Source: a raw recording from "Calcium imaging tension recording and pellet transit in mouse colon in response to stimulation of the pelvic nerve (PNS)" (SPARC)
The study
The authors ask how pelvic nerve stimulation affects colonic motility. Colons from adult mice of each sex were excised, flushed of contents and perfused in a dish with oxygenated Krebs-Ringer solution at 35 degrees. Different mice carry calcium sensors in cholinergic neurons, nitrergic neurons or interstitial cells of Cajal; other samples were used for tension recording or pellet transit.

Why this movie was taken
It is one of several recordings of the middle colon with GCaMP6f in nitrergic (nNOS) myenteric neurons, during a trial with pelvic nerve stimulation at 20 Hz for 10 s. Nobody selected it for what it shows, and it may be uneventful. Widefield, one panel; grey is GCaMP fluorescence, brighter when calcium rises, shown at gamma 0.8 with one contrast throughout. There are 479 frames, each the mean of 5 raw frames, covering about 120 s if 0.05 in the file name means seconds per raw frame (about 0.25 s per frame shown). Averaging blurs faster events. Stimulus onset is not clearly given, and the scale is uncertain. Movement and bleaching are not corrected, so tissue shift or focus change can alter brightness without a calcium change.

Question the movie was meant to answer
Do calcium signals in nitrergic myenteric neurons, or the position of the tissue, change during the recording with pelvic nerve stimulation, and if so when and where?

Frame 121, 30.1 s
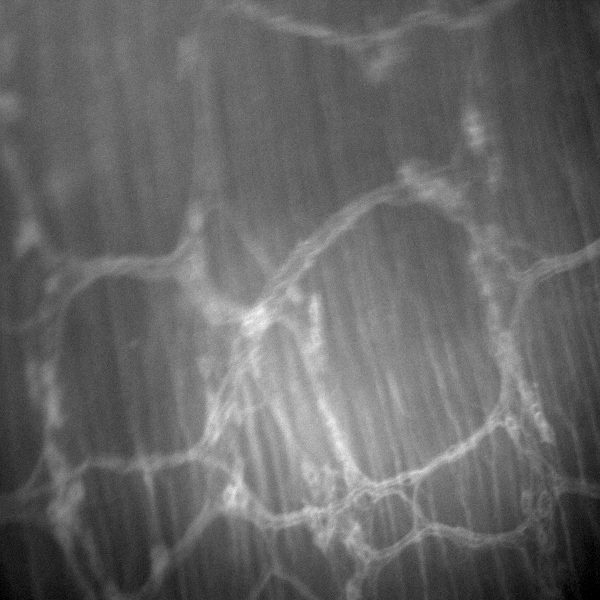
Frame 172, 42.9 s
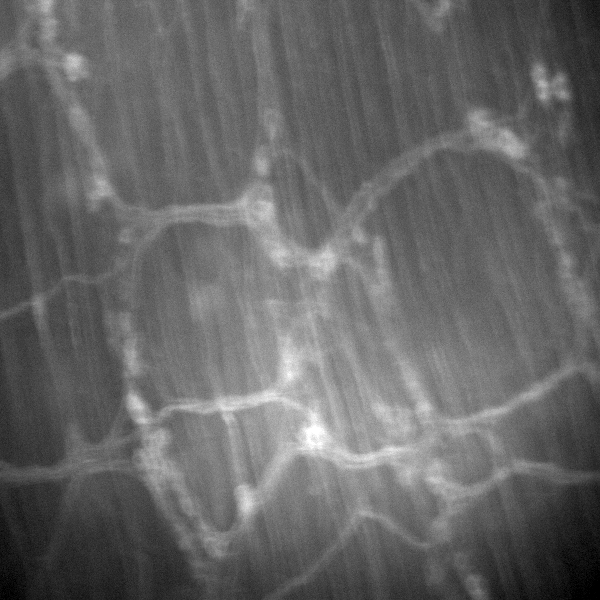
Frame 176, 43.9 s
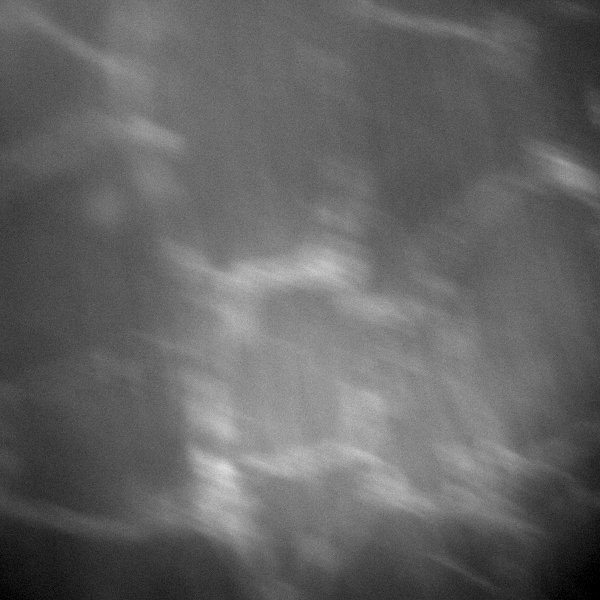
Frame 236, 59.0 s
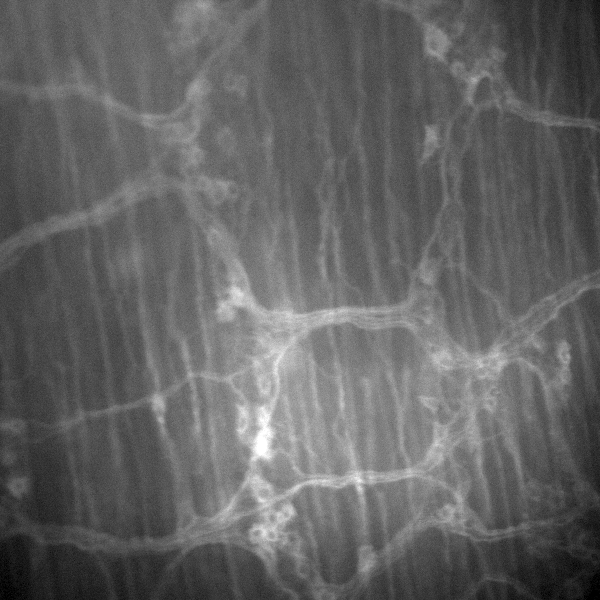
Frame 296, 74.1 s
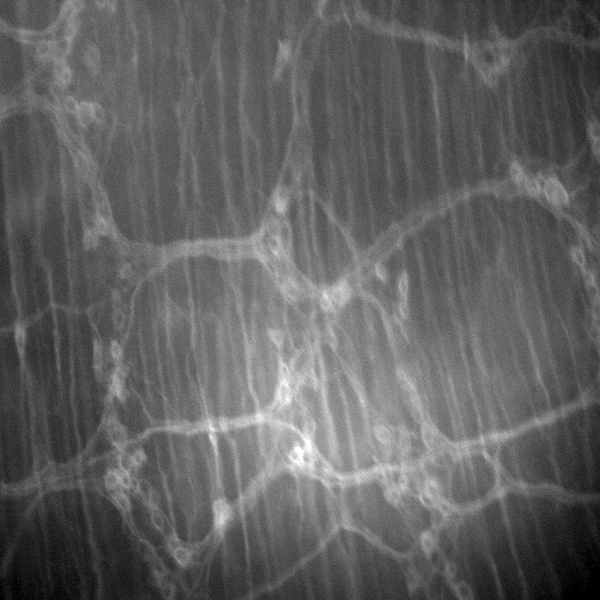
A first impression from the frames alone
A newly exposed group of nitrergic somata is very bright just after the jerk, then fades within a few seconds. At 47.9 s several somata in this newly exposed tissue stand out strongly and one compact soma looks saturated, although it is not in the best-lit centre. By 51.2 s the same cells are much dimmer while focus is better, and by 54.7 s they are weak. Over the same interval the soma on the nearby strand, which also moves, stays bright. The notes discuss the chain and one other soma but not this group. It could be a brief nitrergic population response to the contraction or its trigger, either synaptic or through stretch. The group does drift toward the dimmer edge and was not seen before the jerk, so there is no baseline and part of the fading is illumination.

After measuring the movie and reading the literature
Bright neurons fade mostly by leaving the light
Gut neurons that look very bright just after the bowel wall jerks mostly dim because they drift out of the brightest part of the microscope's light, so the movie does not show a brief shared burst of activity, although a smaller decline in some cells cannot be excluded.

What the movie cannot show comes first: these cells have no baseline, the data are clipped at the display ceiling, there is no flat-field image, and after about frame 202 no cell can be compared at one position. Frames are means of five and the contrast is fixed; averaging blurs the jerk (frames 176-180) but cannot create a ten-second fade. The display ceiling does flatten the peak and makes one soma look saturated.

When the colon wall jerks at about 44-46 s, a column of nitrergic somata enters from the left, looks very bright, then dims over about ten seconds. This is real in the pixels.

The movement supplies a control. The tissue overshoots rightward until about frame 188 and creeps back, so each soma crosses nearly the same field position twice. Of 8 group somata, 5 return at 0.96-1.13 of their outbound flux, including the compact soma (1.01), and 3 return at 0.86-0.91. An injected 3 s or 6 s decay in the compact soma would have given about 0.2-0.3 or 0.45-0.6. None of the 8 shows that. Sharpness improved between passes, so focus was not matched.

The bright phase coincides with the closest approach to the lit centre, similarly placed in four movies. The strand soma stayed bright because it remained there. Later, compact and lower somata hold their ratio to local background (0.81-0.99, 0.64-0.77), but the pair falls from 0.64 to about 0.36. That one goes against a purely positional account. So do node, topR and gangMid outside the group (0.81-0.86), though they also argue against a response specific to this group. Focus or single-cell calcium decline could explain them; neither is settled.

Other movies are mixed. In other4 one entering soma rises 32 to 76 and falls to 31 in raw flux, but stays within 63-87 after flat correction. In other2 a ganglion goes from 44 to 81 raw. Corrected, it runs from 41-58 before the jerk to 82, then 50-66: a residual rise that may be a contraction response, or focus. In other3 neither of two entering somata repeats the strong fade, and one declines modestly at constant illumination.

The probable source paper reports short-on and long-on nitrergic neurons after contraction onset, with PNS given 30 s into each video; the passages read do not mention this group. A few-second population response is not supported. The seen part is that most of the fade follows position; illumination as cause is inferred, and modest decline in individual cells stays open. The practical lesson is that newly entering cells need position matching before their fading is read as calcium.

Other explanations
(1) A shared response of the group decaying within seconds (synaptic or stretch): about 5%. For: raw look; a published short-on class exists; far-left groups fall slightly. Against: 0 of 8 somata decays at a 3-6 s time constant at matched positions. A slow 10-12 s response is less well excluded: it would be partly visible over 5 s and 5 of 8 show no fall.
(2) A modest calcium decline in some cells: about 40%. For: pair (pair/compact 0.61 to 0.43 while edge3/compact 0.62-0.75; larger discs do not recover it); triple, chainL and gangL2 at 0.86-0.91. Against: 3 of 6 structures outside the group fall as much or more (node 0.81, topR 0.86, gangMid 0.83) while strand, chainU and chainL2 are 0.97-1.07, so the fall is not specific to the group; the pair and topR are blurrier late, and triple and chainL lie near the edge.
(3) The compact soma is steadily bright over the visible window: about 80%. Whether from expression, high resting calcium or a 'long on' response is untested.
(4) Bleaching or focus as main cause: about 5%. A shared bleach would lower all somata, but compact and edge3 do not fall at matched positions.

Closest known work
Nearest: PMC11937701 (opened; passages read). Same kind of preparation and cells; reports short-on and long-on nitrergic neurons just after contraction onset. Differs: its cells have a baseline and stabilised motion; here there is no baseline and most of the fade follows position. Nothing biological is left as new.
PMC4639702 (opened; passages read): nNOS-GCaMP3 neurons in mouse colon, some reduce and others increase transients around a CMMC. Differs: spontaneous CMMC, other sensor.
PMC8766855 (opened; passages read): vignetting biases functional images from centre to edge and is often uncorrected. Same kind of artefact; differs: brain, no large tissue movement.
PMC3388088 (not opened; search result only): mechanosensitive myenteric neurons in mouse intestine; a lead for the stretch reading, not a test.

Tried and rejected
Flat-field from one movie: contains tissue glow, so four movies and three black offsets were used; the range is wide at the dim edge (compact at frame 224: 0.85-1.43; pair 0.60-0.94). Brightest-80-pixel signal: dominated by focus and saturation. Fast fluctuations: SD about 3-6% in trackable cells; compact, pair and edge3 correlate at 0.4-0.7, which may be shared focus or calcium and was not resolved. Tracks of triple, ringL and chainL after about frame 203 fail at the border and were dropped. The out-of-focus bright patch called 'bead' falls to a third or less, but it is not an identified soma and was excluded. The first motion script failed and was replaced.

